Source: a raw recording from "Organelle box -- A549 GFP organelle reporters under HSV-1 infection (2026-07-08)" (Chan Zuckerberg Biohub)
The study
Live human A549 lung adenocarcinoma cells, each well carrying one GFP-tagged organelle marker, are left uninfected or given mCherry-tagged herpes simplex virus 1 (HSV-1) at MOI 3, and imaged by spinning-disk confocal.

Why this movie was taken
It is one of 32 infected fields (wells B3, C3) with this marker, alongside 18 uninfected fields (A3, D3), collected to follow organelles during infection; nobody chose it for its content. Well C3, virus added. Four panels of one field: top left, GFP-TOMM70 (mitochondrial outer membrane), a maximum projection that may not span the whole cell depth; top right, label-free phase, one plane; bottom left, viral mCherry, which fills infected cells, one plane; bottom right, Hoechst (DNA), one plane. Seven frames, at 0, 3, 6, 9, 12, 15 and 18 h after virus addition; 0.351 µm per pixel. Fluorescence is shown with gamma 0.7 and fixed contrast, and the brightest parts can saturate. Bleaching, drift and focus are not corrected. Cells can move, divide or detach unseen between frames. Fields of one well may overlap and are not independent replicates.

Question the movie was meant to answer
What, if anything, changes in mitochondria, cell shape, nuclei and viral mCherry over 18 h after virus addition, and when, compared with uninfected fields?

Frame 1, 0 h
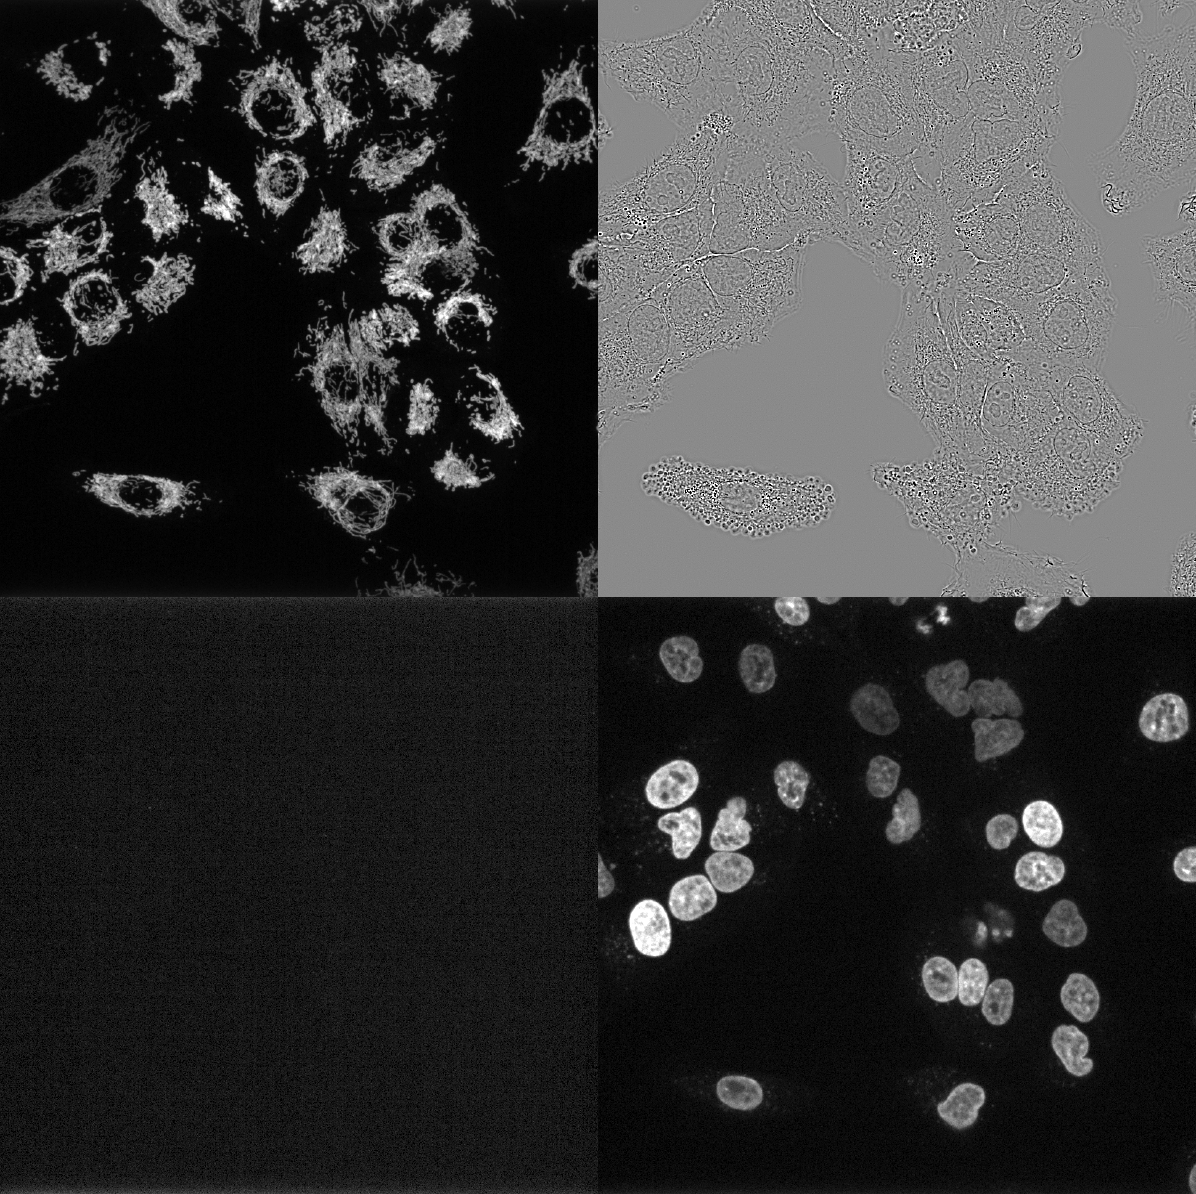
These A549 cells are lung-derived epithelial cells growing in flat islands, and at this point they look like the uninfected cultures of the same experiment. TOMM70 is an outer-membrane receptor that helps import proteins into mitochondria, so its GFP tag outlines each cell's mitochondrial network. Most cells hold thread-like mitochondria packed around the nucleus with looser filaments reaching outward, a layout that in other cells depends on microtubule transport and a balance of fusion and fission. Neighbours remain spread and joined along their borders. Most nuclei are smooth ovals or indented, with textured chromatin and dark gaps that are probably nucleoli; their differing Hoechst brightness could reflect DNA content, dye uptake or focus.

HSV-1 is known to deliver its genome to the nucleus, express genes in a cascade, replicate DNA in nuclear compartments and remodel the host cell. The experiment asks when that program reaches mitochondria, chromatin and cell shape. Viral mCherry is at background, as expected before new viral protein accumulates, so this frame cannot show which cells will become infected. At MOI 3, random delivery would leave about 5% of cells without an infectious dose.

The culture is not uniform. One cell near the upper edge holds two compact, bright DNA masses side by side, probably separating chromosomes of a dividing cell, and one in the central island holds scattered, blurred DNA lumps that could be an abnormal division or a dying cell. The isolated spindle-shaped cell and two cells at the lower island margin are fringed with round blebs. Uninfected fields also contain blebbed cells at 0 h, so this is not a sign of infection.

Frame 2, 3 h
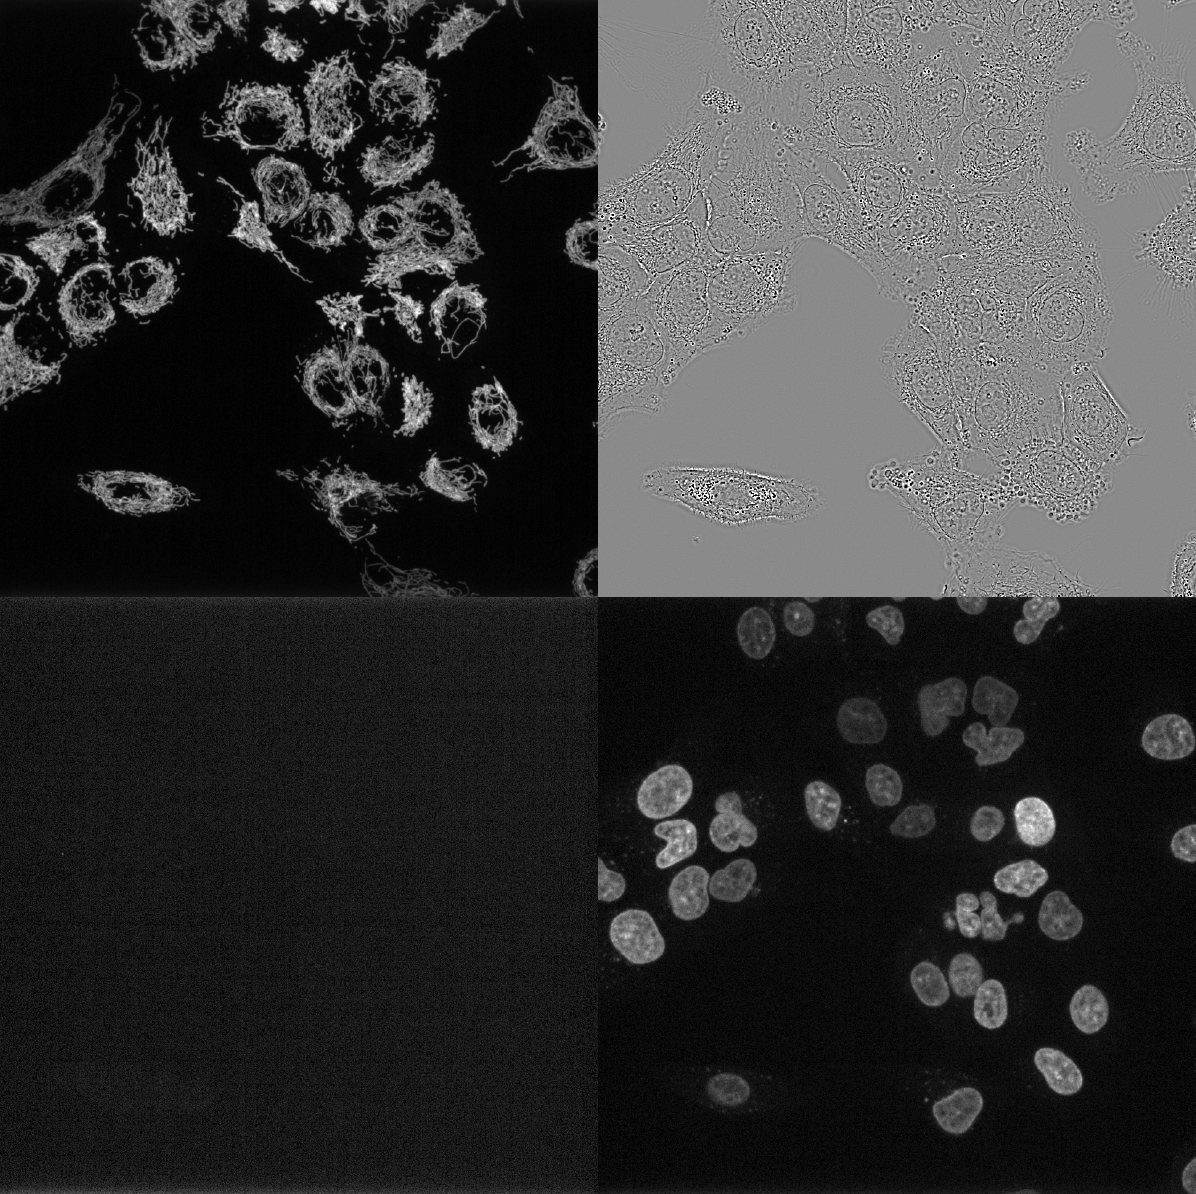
These cells are still early in any infection: viral mCherry remains at background. In other cells HSV-1 immediate-early genes are usually active by now, so the reporter may simply lag behind expression, synthesis and fluorophore maturation.

The mitochondria are already changing. Many networks have become longer and more open, with distinct filaments curving around nuclei and, in a few cells, reaching far into the cytoplasm. The average connected stretch of mitochondrion rises from about 12 to 16 µm. Uninfected fields imaged the same way stay near 12 µm, so the lengthening goes with virus addition and is unlikely to be focus alone. More fusion or less fission would produce it; in other cells HSV-1 infection is reported to elongate mitochondria (PMC11045090). The isolated spindle-shaped cell has lost most of its peripheral blebs and now has smooth edges, perhaps through recovery from handling stress.

The central-island cell with scattered DNA lumps was probably in a faulty mitosis: two lobed nuclei with small satellite bodies, likely micronuclei, now lie there beside separate mitochondrial clusters. The paired compact DNA masses near the upper edge are gone. Most other nuclei are intact; their weaker Hoechst signal could be bleaching or focus.

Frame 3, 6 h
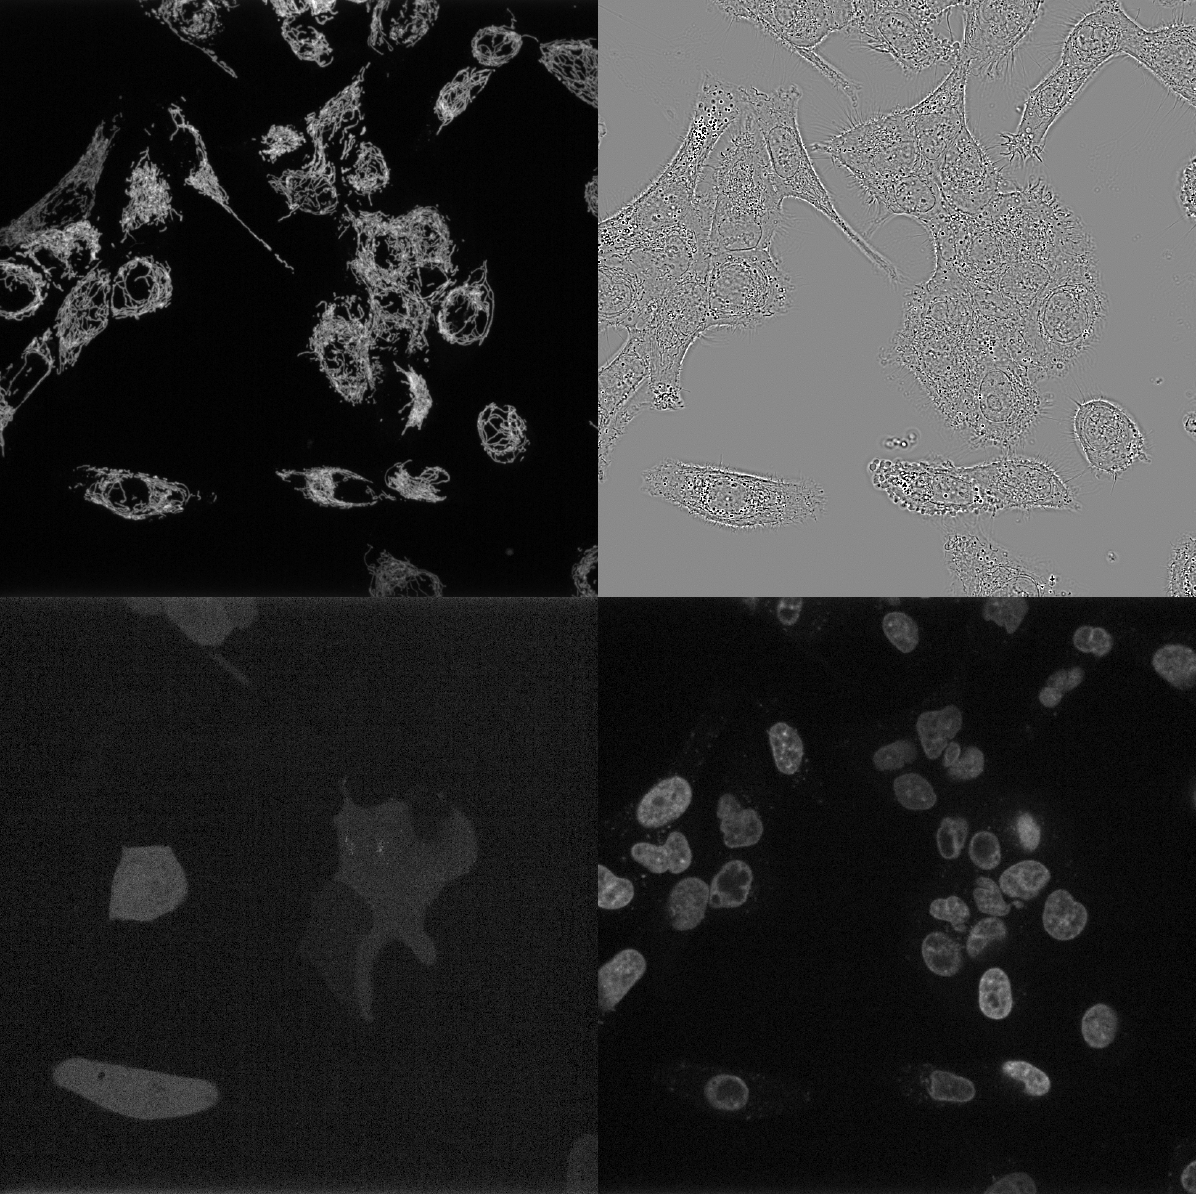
Several cells have now begun making detectable viral protein: mCherry fills the isolated spindle-shaped cell, one polygonal cell in the left island and a cell at the upper edge. A weaker, branched patch spans several nuclei of the central island and borders a still dimmer lobe along a distinct step. The uneven onset probably reflects differences in dose, entry time and cell state; mCherry-negative cells may still be infected.

In the three brighter cells, Hoechst now outlines a nuclear rim around a dim interior; the spindle cell's nucleus was evenly textured at 3 h. HSV-1 replication compartments are known to expand and push host chromatin outward (PMC5378911), so this probably marks viral DNA replication, although focus could contribute.

Mitochondrial networks have lengthened further, to an average connected stretch of about 21 µm, roughly twice the starting value, while uninfected fields show no such rise. The polygonal positive cell carries long loops around its nucleus, so early reporter expression goes with elongated, not fragmented, mitochondria.

The islands have pulled apart, leaving retraction fibres, a long-tailed cell and a detached, compact cell with looping mitochondria. The area covered by cells has fallen from about 70% at the start to 59%, whereas uninfected fields kept spreading over the same hours. Retraction therefore accompanies exposure to virus, even in cells that are still mCherry-negative and may simply not yet report infection.

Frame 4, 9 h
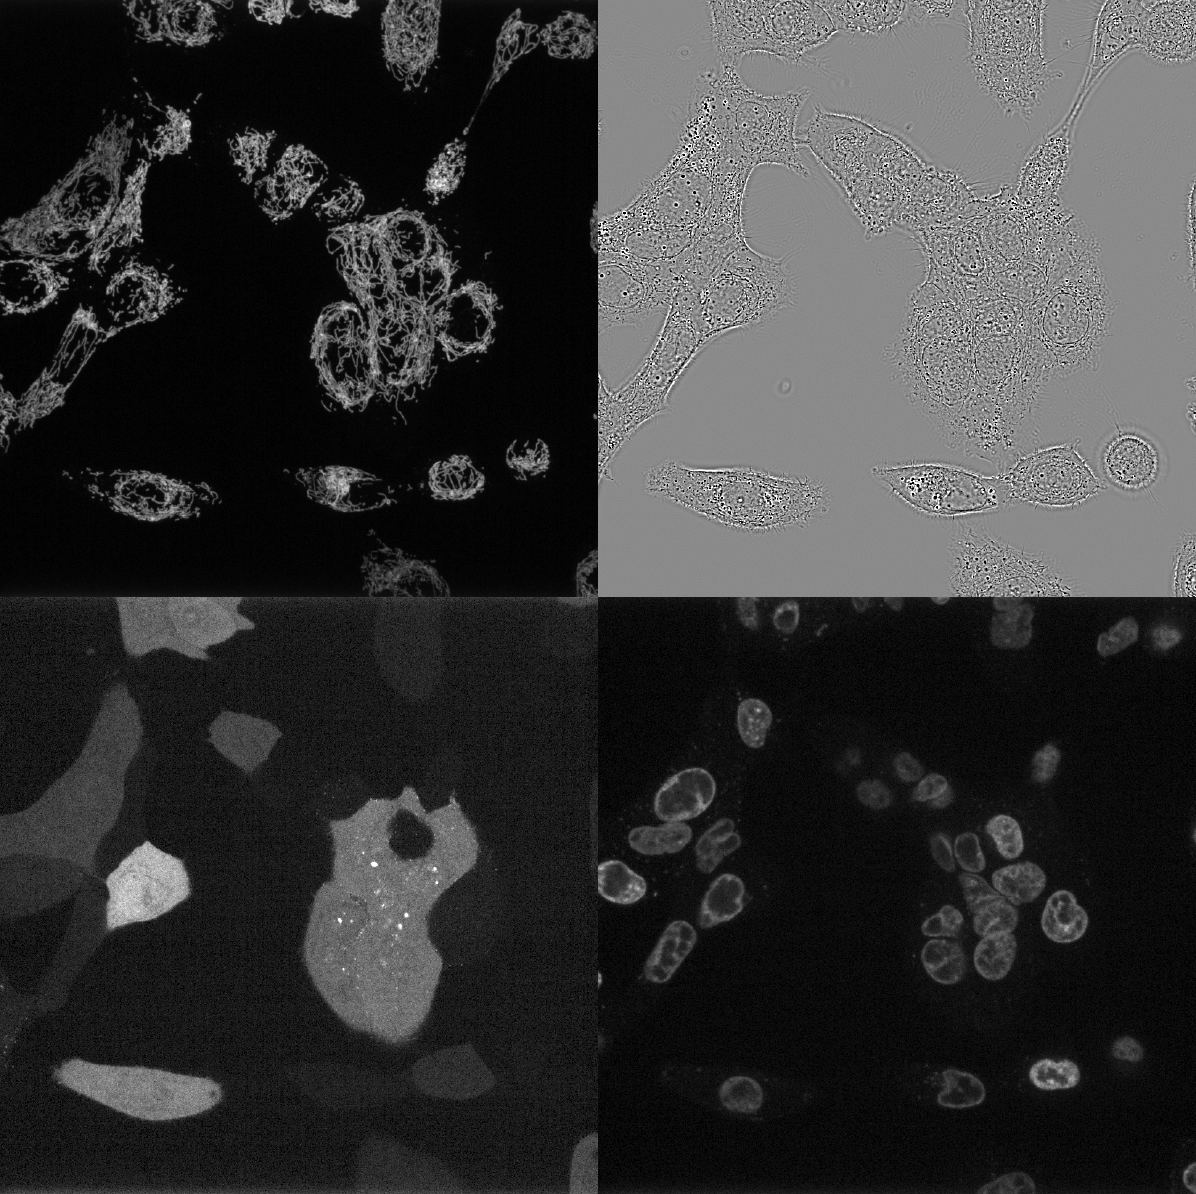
Infection has spread to expression in many more cells, and the central island now behaves like a syncytium. mCherry fills it almost evenly across about six nuclei, and its mitochondria run as long filaments between them. The region enclosed between its two prongs was at background at 6 h and now matches the rest of the mass, as expected if another cell has joined and its cytoplasm has mixed, although the mass could also have spread into that space. HSV-1 entry glycoproteins on infected cell surfaces can fuse neighbours, and that is the likeliest cause. The left lobe, with two nuclei, is slightly dimmer behind a faint border and was weaker still at 6 h, so it is probably a separate cell approaching the same level. One mCherry-free gap coincides with a nucleus, perhaps an unfused cell enclosed by the mass. The bright mCherry puncta could be aggregates or endolysosomes.

In the left island, several nuclei have changed from textured to rimmed with dim interiors while mCherry is still weak, consistent with replication compartments forming before much reporter accumulates. The spindle cell's nucleus looks more filled again, so focus affects this reading.

Mitochondria are no longer uniform between cells. In the brightest left-island cell the long loops of 6 h have broken into short, separate pieces, and the spindle cell's network is shorter too, so fission or lost fusion appears in early, strong expressers while the mass and the weaker cells keep long filaments. The mCherry-negative compact cell has rounded up, and its cause is unclear.

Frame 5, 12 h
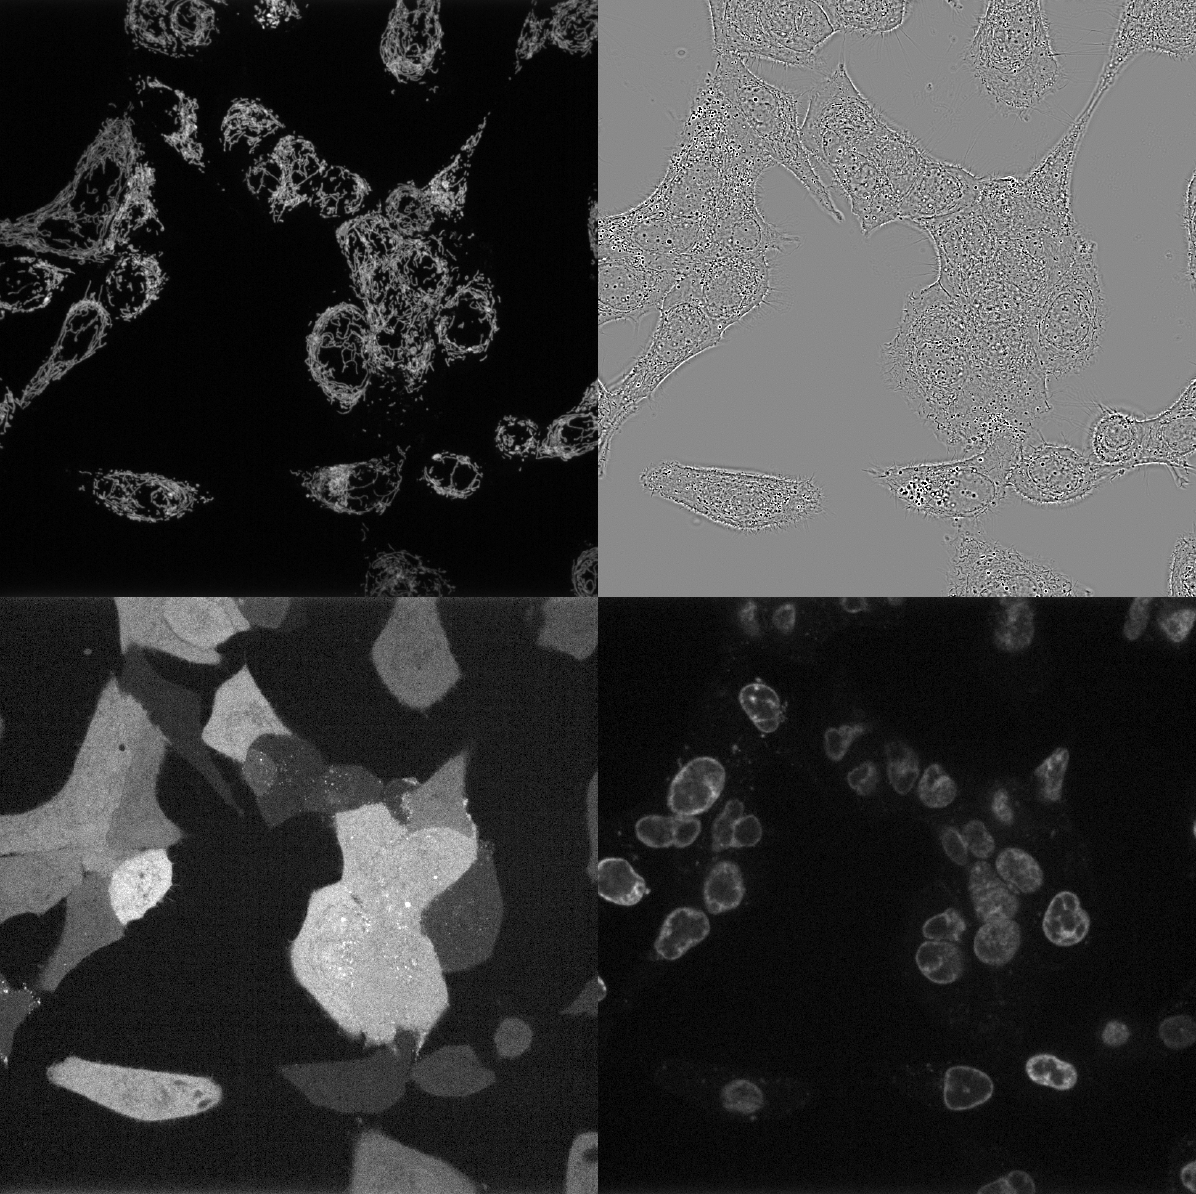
Viral protein production has become nearly general: most cells that were mCherry-negative or barely positive at 9 h, including the rounded cell, now express it at varying strength, probably mixing late starters from the inoculum with cell-to-cell spread. The syncytium has roughly doubled in mCherry throughout, but sharp mCherry steps against its neighbours show that these cells have not freely shared cytoplasm. The left lobe, slightly dimmer than the mass at 9 h, is now slightly brighter behind the same border, which supports a separate cell. The nucleus in the gap now appears in a dim, puncta-lined cell at the margin, supporting the idea of an unfused cell that has since been displaced.

The brightest left-island cell has shrunk by about a quarter, leaving fine retraction fibres. Weakened adhesion during infection is likely, and contraction may add to its brightness. In the vesicle-rich cell, a notched nucleus has become smooth, with a thin DNA rim, while mCherry is weak, as expected if replication compartments fill it.

Mitochondria are now shorter and more crowded in the syncytium and remain in short pieces in the brightest left-island cell, while the large left-island cell keeps long filaments. The shift toward shorter networks is gradual and cell by cell, with no general collapse.

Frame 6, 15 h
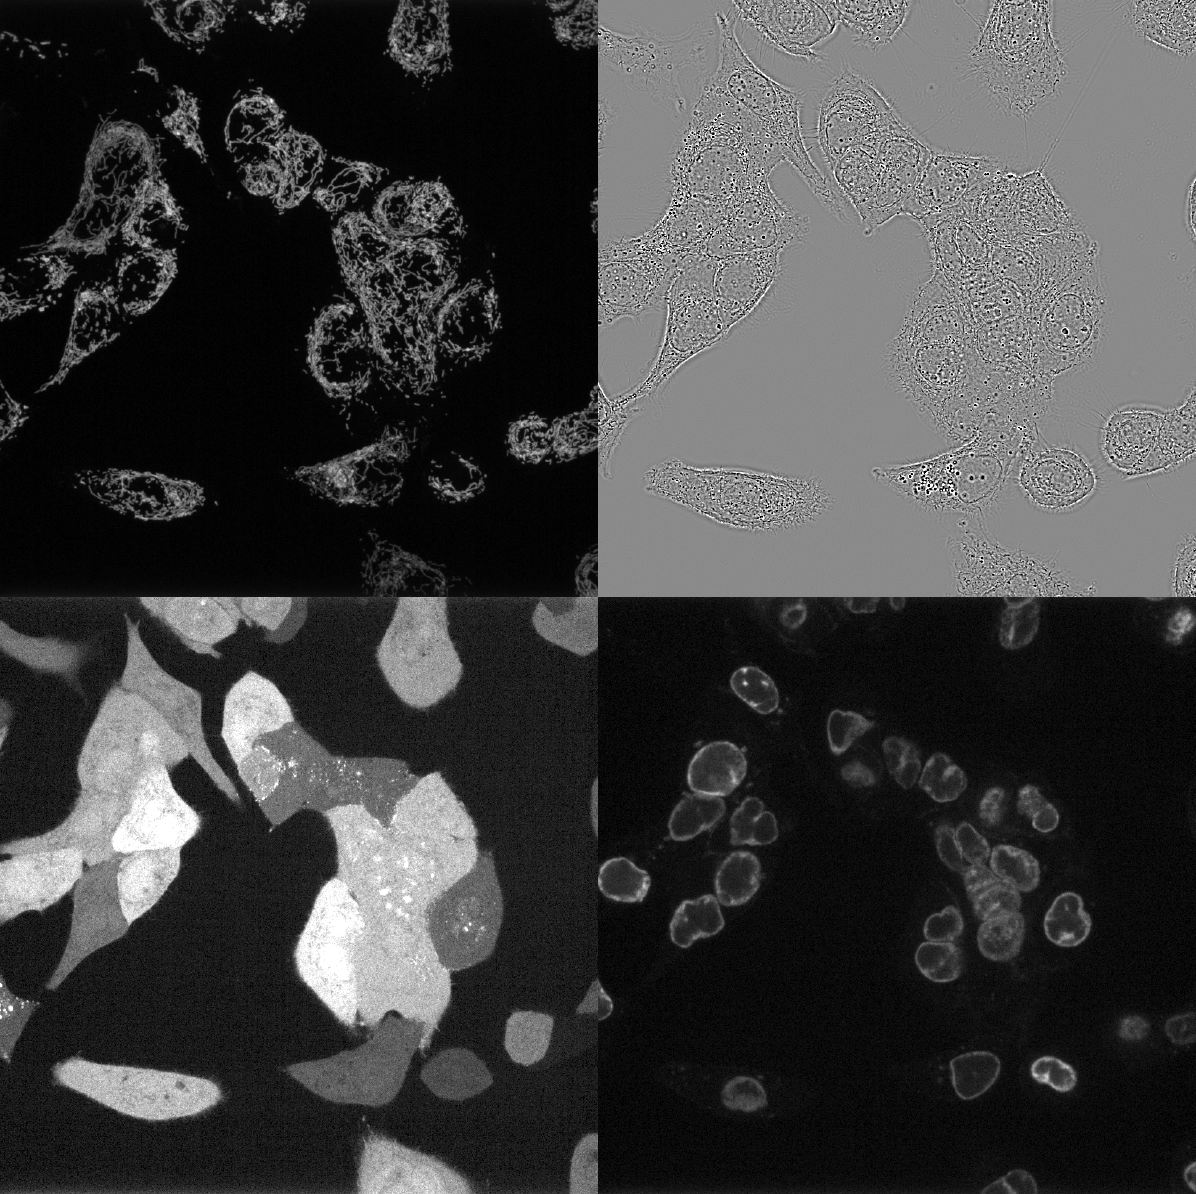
Infected cells keep building up viral protein at different rates, and the boundaries of the central fused mass become clearer. The left lobe has brightened far above the mass behind a sharp border, so it is an unfused cell. The upper neighbour, separated by a sharp mCherry step at 12 h, has roughly doubled and now nearly matches the mass. A fusion pore could explain that, but the mass itself brightened slightly over the same interval instead of being diluted, and other separate cells rose as much or more, so the neighbour may simply have caught up by its own expression.

Viral protein continues to accumulate in the left island, most strongly in a cell that was moderate at 12 h. The cell that had shrunk there has stayed about as small, so its retraction has held and not reversed. More of the island's nuclei have smooth DNA rims around dim interiors, consistent with expanding replication compartments.

The mCherry puncta have enlarged and clustered near the nuclei of the mass, perhaps as aggregates or endolysosomes. Mitochondria keep shortening across the field: the mass holds shorter, more separate pieces than at 9 h, and the dim cell beside it has begun to break up its long filaments. The large left-island cell still carries long ones, so cells differ in how far they have gone.

